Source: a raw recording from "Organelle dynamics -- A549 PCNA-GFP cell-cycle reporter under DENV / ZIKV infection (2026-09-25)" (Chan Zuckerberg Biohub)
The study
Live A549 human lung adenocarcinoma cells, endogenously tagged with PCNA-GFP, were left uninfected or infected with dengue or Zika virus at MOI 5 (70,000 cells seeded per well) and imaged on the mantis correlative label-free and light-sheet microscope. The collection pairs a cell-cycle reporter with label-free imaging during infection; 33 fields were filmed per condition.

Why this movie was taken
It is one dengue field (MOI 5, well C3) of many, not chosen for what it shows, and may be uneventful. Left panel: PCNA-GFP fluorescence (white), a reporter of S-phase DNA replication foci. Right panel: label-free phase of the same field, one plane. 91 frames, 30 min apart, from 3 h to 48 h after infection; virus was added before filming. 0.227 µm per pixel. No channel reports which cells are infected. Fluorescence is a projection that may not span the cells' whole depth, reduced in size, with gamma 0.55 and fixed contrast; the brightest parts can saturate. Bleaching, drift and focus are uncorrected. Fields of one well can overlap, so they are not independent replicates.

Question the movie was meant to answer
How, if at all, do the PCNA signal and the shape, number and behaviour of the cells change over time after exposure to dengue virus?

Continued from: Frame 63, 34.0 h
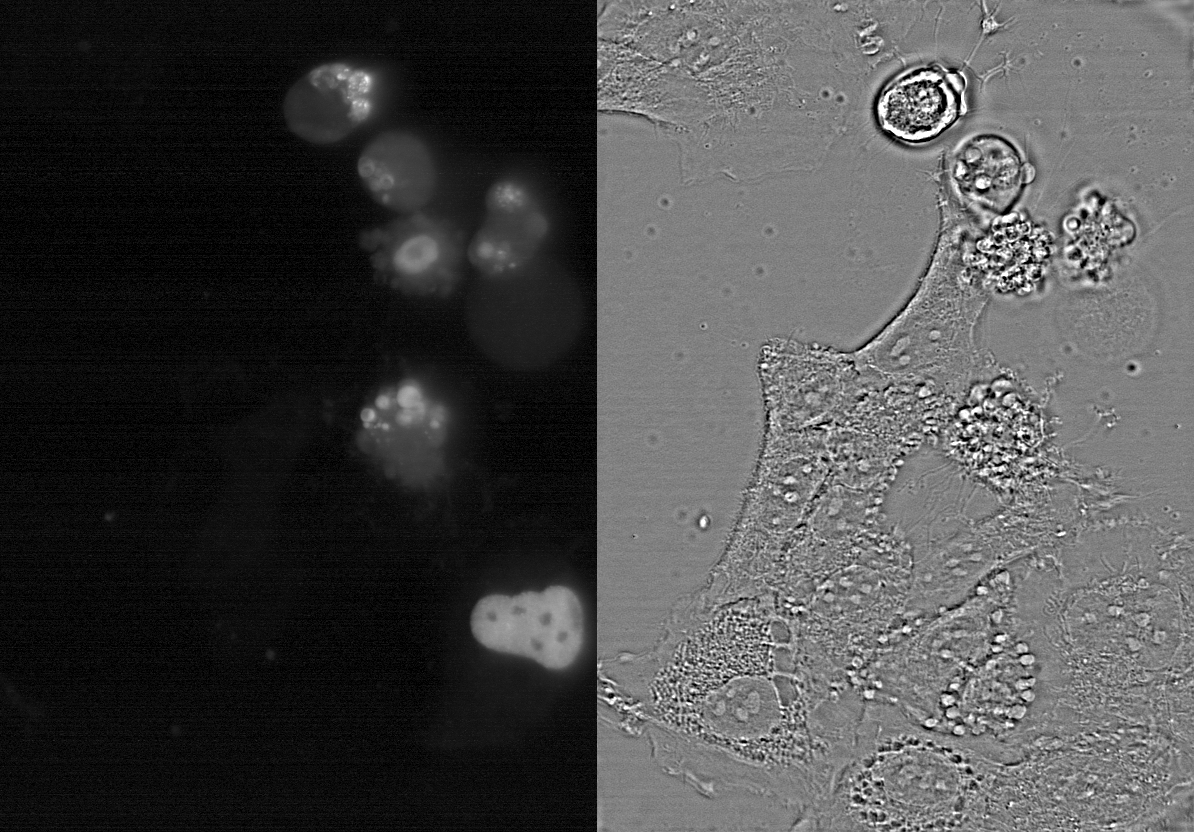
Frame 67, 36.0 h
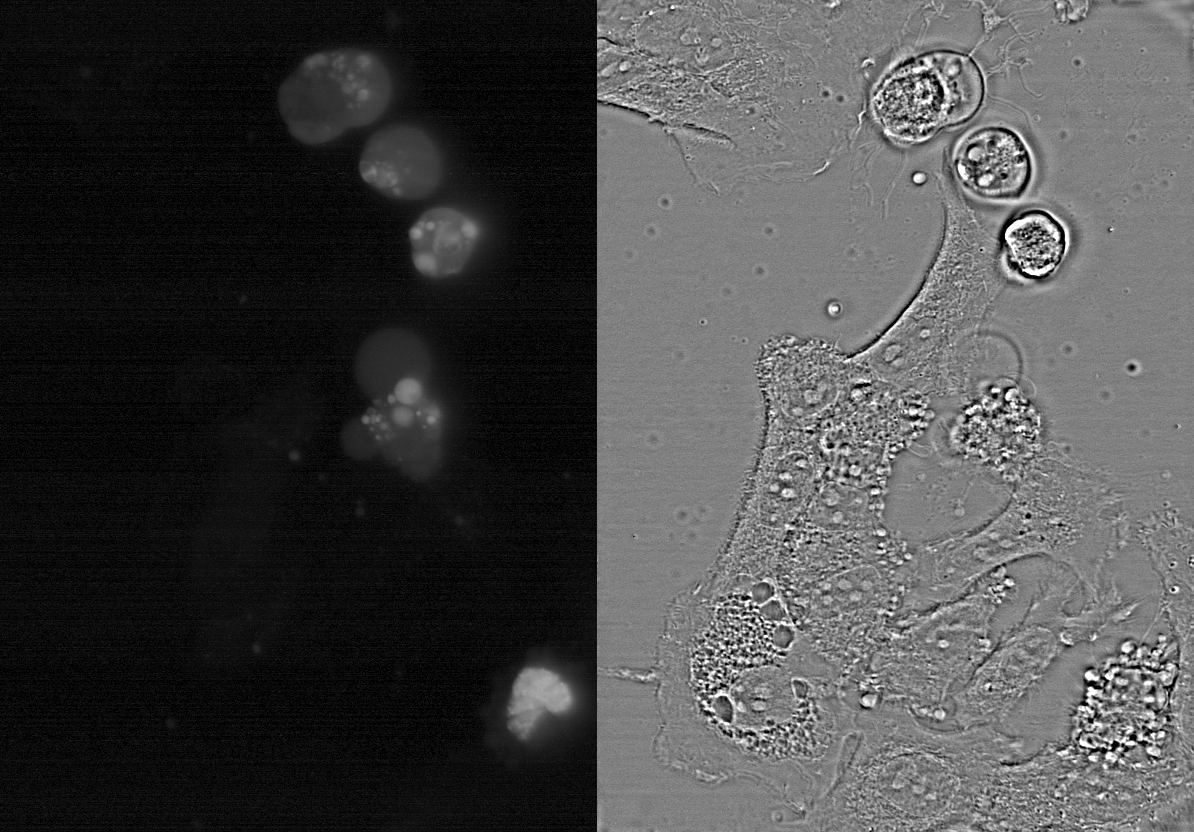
The right-edge cell dies after about 8–9 h in apparent G2, probably the eighth death here. Its PCNA is smooth around dark nucleoli at 35.5 h; by 36 h the clamp is a shrunken, lobed mass inside a heavily blebbed body. Without whole-cell PCNA dispersal, apoptosis fits better than mitosis. No intact, brightly labelled nucleus remains in view, while many nearly unlabelled cells stay spread. Because their corpses would show in phase, easier scoring of labelled nuclei cannot fully explain this bias; the labelled cells may be more vulnerable, with or without dengue.

The last upper daughter's PCNA oval gives way to scattered bright bodies by 35 h, supporting apoptosis. The former replicator's corpse inflates dim, PCNA-filled blebs from 35 h, fitting secondary necrosis.

The newly divided island cells lose their blebs and flatten, and one perinuclear vesicle ring disperses by 35 h, so vesiculation can reverse. The vesicle-filled cell survives with larger vacuoles, while an upper-island neighbour turns more granular, its fate unclear.

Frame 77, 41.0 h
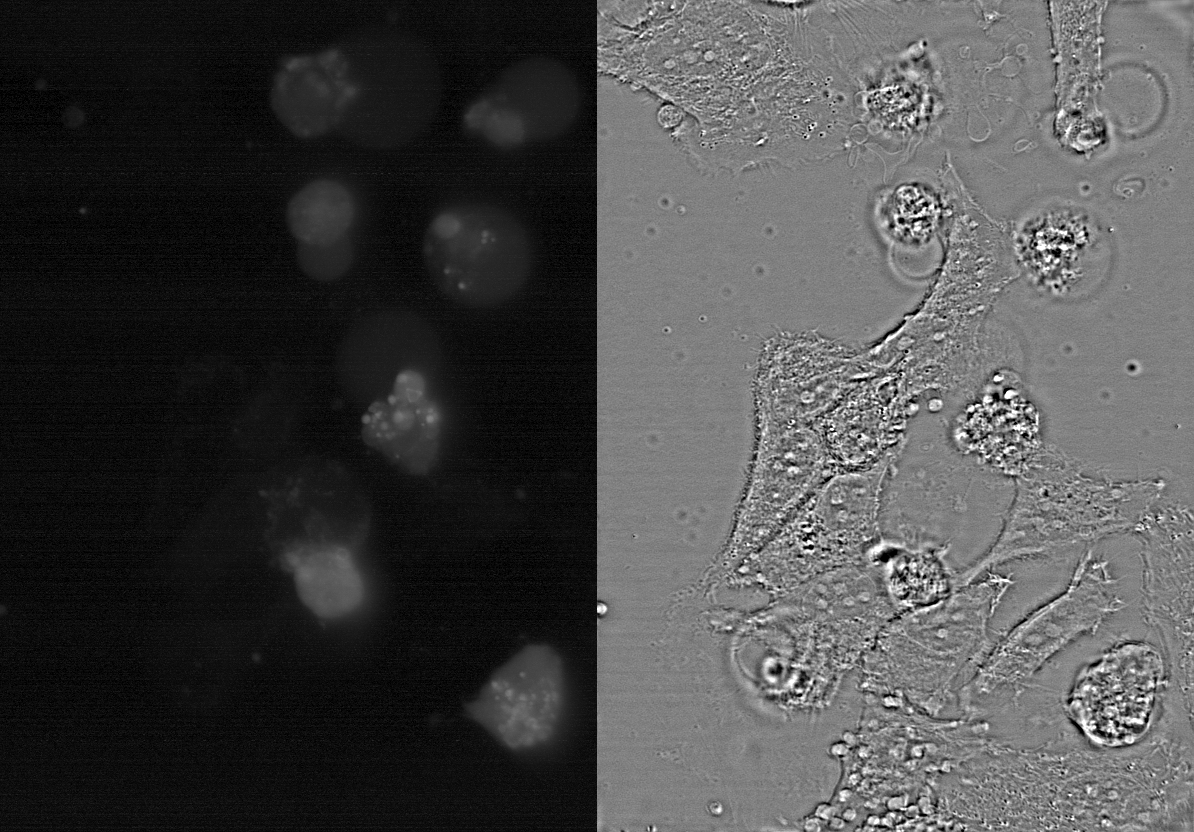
The vesicle-filled lower-island cell dies, probably the ninth death here and the first clear one in a nearly unlabelled cell. It is still spread at 37.5 h, contracts around its vacuoles at 38 h, is rounded by 38.5 h, and by 41 h is a small refractile remnant beside a thin-walled balloon. It never re-spreads, so failed membrane integrity after collapse fits better than mitosis. Vulnerability is therefore not confined to strongly labelled cells, and vacuolation again precedes death, this time by about 5.5 h. Its infection remains unmarked.

The neighbour whose perinuclear vesicle ring had dispersed by 35 h meets the opposite fate and most likely divides. It lies flat around an intact nucleus at 37 h, is a sphere held by retraction fibres at 38 h, appears as two bodies at 38.5 h, and re-spreads from 39 h with margins crowded with blebs. Mitosis thus still occurs about 38 h after exposure.

The right-edge cell's PCNA mass breaks into many bodies by 37–37.5 h, confirming death, then diffuse signal fills the corpse by 38.5 h, probably as nuclear and membrane barriers fail. Other corpses swell into dim PCNA-filled balloons, fitting secondary necrosis. The newly arrived labelled bodies probably drifted in, so I do not count them as deaths. Most other weakly labelled cells remain spread.

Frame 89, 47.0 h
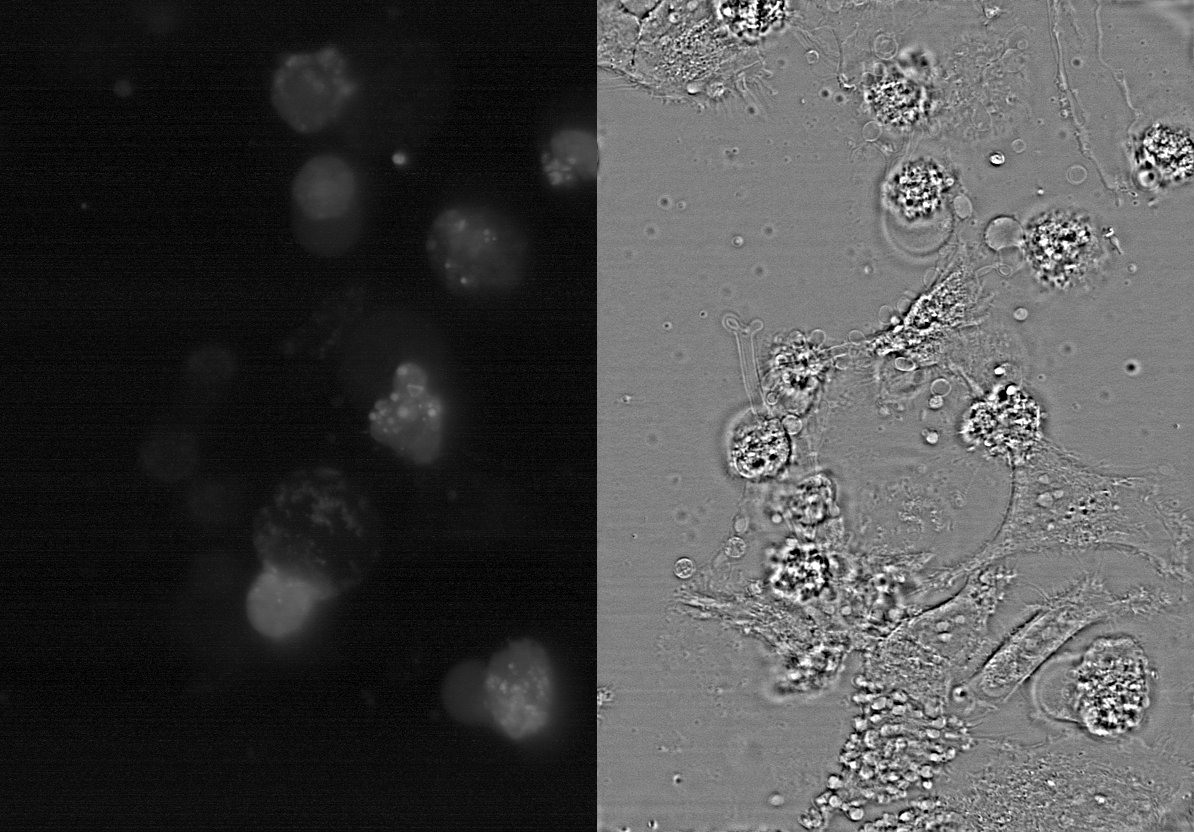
The weakly labelled island, mostly spread until now, is collapsing cell by cell. Its outer margin pulls in at 42 h, and two rounded bodies stand there by 42.5 h. A third contracts nearby by 44 h and a fourth lower down by 46 h. The first pair could suggest division, but neither re-spreads over four hours and both stay granular, so death fits better. Faint PCNA fills these bodies without a clear nucleus, probably concentrated by rounding. At the top edge another spread cell turns into a blebbed mass at 42.5 h and stays a compact granular ball. At least five more cells are therefore likely dying, so strong tagging only marked those that died earlier. The clustering could reflect spreading infection, shared stress or loss of neighbours; dengue remains unmarked.

The upper island cell shrinks to a granular strand by 43 h, its fate unclear. Another top-edge cell withdraws by 46 h, leaving long fibres. The balloon of an old labelled corpse, already faintly mottled at 41 h, enlarges from about 45.5 h and its thread-like signal grows clearer, perhaps spilled organelles or debris rather than replication foci.

The bleb-fringed pair at the lower edge stays attached with blebs over more of its surface, and a few neighbours remain flat.

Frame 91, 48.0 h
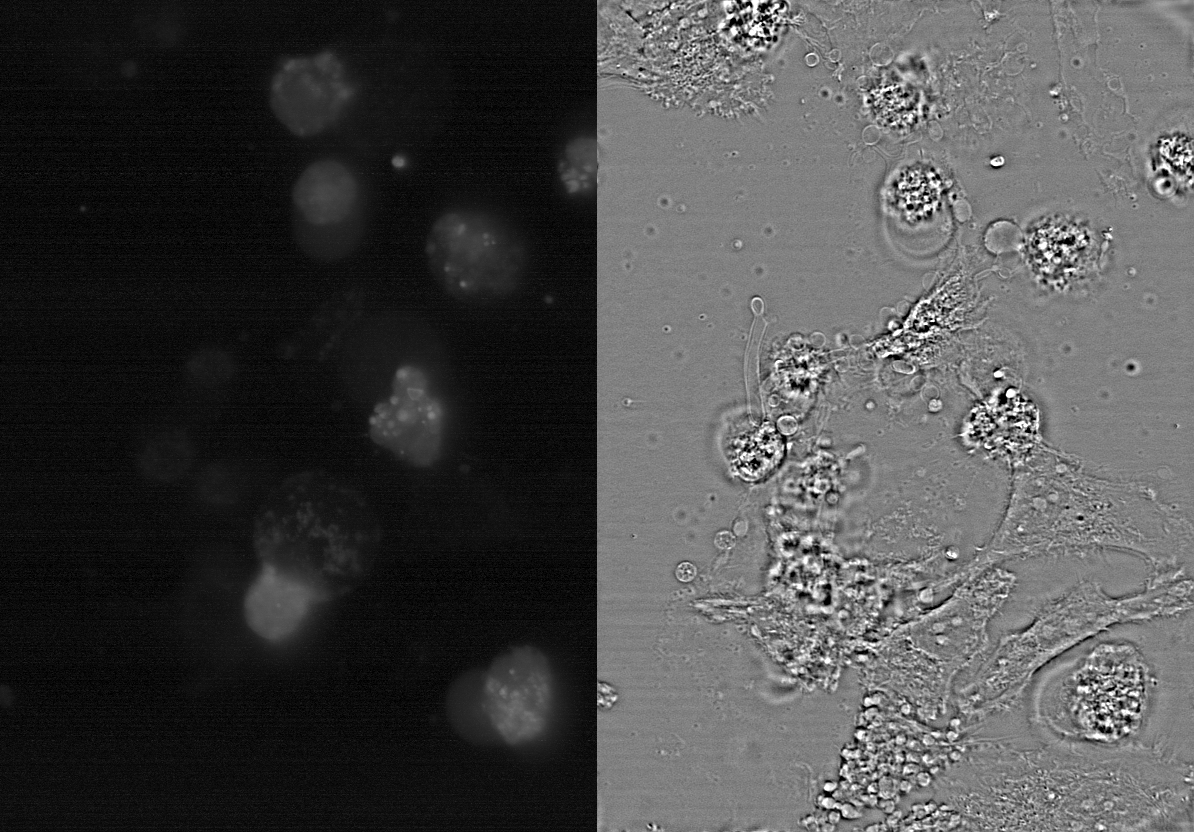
The island's collapse continues, while a few flat cells remain active. Its lower rounded cells merge into one crowded mass of blebs, and none of the earlier rounded bodies re-spreads, strengthening the case for death over division. The granular strand above also stays contracted. Nearby, a narrow spindle cell spreads and extends away from the dying cluster, so at least one survivor still remodels its cytoskeleton and adhesion.

The thread-like signal in the old corpse's balloon rearranges and becomes more dotted by 48 h. That fits loose debris or organelles drifting in fluid better than PCNA on chromatin. Other corpses barely change their clumps, as expected of inert remains.

Across the movie, cells replicated and divided before deaths began around 21.5 h, and divisions among weakly labelled cells continued to about 38.5 h. Death struck in apparent G1, in G2 and within a few hours of finishing S phase, so a single cell-cycle block does not explain it. Uninfected fields filmed with the same layout and timing keep dividing to 48 h without such a wave of death, so imaging alone is an unlikely cause. Delayed dengue-induced death is the more plausible one, but without an infection marker no single death here can be assigned to the virus.

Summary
PCNA-GFP reports each cell's cycle stage: the clamp is diffuse in G1 and G2, forms foci at clustered replication forks in S, and spreads through the cell when the nuclear envelope breaks down. Cells initially cycled out of step. The upper cell was replicating at 3 h, left S phase by about 9.5 h, divided at 14–14.5 h, and its daughters had rebuilt nuclei by 15.5 h. Three island cells entered S phase near 9, 10.5 and 17 h. Weakly labelled cells also divided, at about 7, 19.5, 23.5, 28.5, 32.5 and most likely 38.5 h.

From about 21.5 h, labelled cells died one after another, usually within one or two intervals. They contracted and blebbed while PCNA condensed and fragmented, fitting apoptosis. Corpses then ballooned with diffuse PCNA, probably as membranes failed. By 36 h no intact, brightly labelled nucleus remained. A weakly labelled cell died around 38–41 h, and much of its island collapsed from 42 h. A few flat cells survived at 48 h.

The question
This movie answers it partly. It shows the changes clearly: PCNA moves from normal cycling patterns (3, 15.5 and 24 h) to condensed fragments and dim, leaky signal (34 and 48 h), while spread cells become blebbed, rounded corpses. Some vacuolate first. Attached cells decline markedly, although drift prevents an exact count. Deaths occurred in apparent G1, in G2 and within about 3 h of finishing S, so no single-stage arrest explains them.

Other fields sharpen this. Three uninfected fields, from one well and with the same layout and timing, kept bright intact nuclei and dividing cells to 48 h, with only occasional corpses. A second dengue field of the same well lost several labelled cells from about 25 h, and a Zika field filled with corpses. Virus exposure is therefore a better explanation than imaging alone. In other work A549 cells given dengue show an ER-stress response by 24 h (PMC2045667), close to when deaths begin here. But infected cells are unmarked, each condition is one well, and density differs, so the cause of each death is not shown.

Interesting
First, G2, not S, looks unusual. S phase lasted about 13, 17 and 12 h in three cells, within or just beyond the roughly 12.5–16 h of uninfected cells here, so it gives no clear sign of replication stress. G2 lasted about 1.5–3 h in three uninfected cells (about 2 h in HeLa, PMC3447815), but 4–5 h in the upper cell, and about 9.5 and 8.5 h in two cells that died without mitosis. One labelled cell in the other dengue field stayed G2-like for about 21 h. Delayed mitotic entry in virus-exposed cells is a guess of moderate confidence, from few cells. Scoring G2 length across all mock and dengue fields, with cyclin B1 and dengue antigen staining, would test it.

Second, brightly labelled cells mostly died before weakly labelled neighbours, and both tracked daughters died within about 4 h of each other. Labelled cells survive in uninfected fields, so the tag and light are not lethal by themselves; they might still sensitise infected cells, or the labelled cells might be more permissive, and sisters might inherit infection. The order is clear, but the sample is small. Track GFP level, lineage and dengue antigen together, with an unilluminated infected control.

Third, vacuolation preceded death in both upper daughters and a lower-island cell, yet the cell whose perinuclear vesicle ring dispersed by 35 h most likely went on to divide at 38.5 h. Dark droplets also build up in uninfected cells late on, so not all vesicles reflect virus. Vesiculation may be a reversible stress state that sometimes becomes lethal; I hold this with moderate to low confidence. LAMP1, ER, lipid-droplet and NS3 or dsRNA markers would identify the vesicles and link them, or not, to infection.

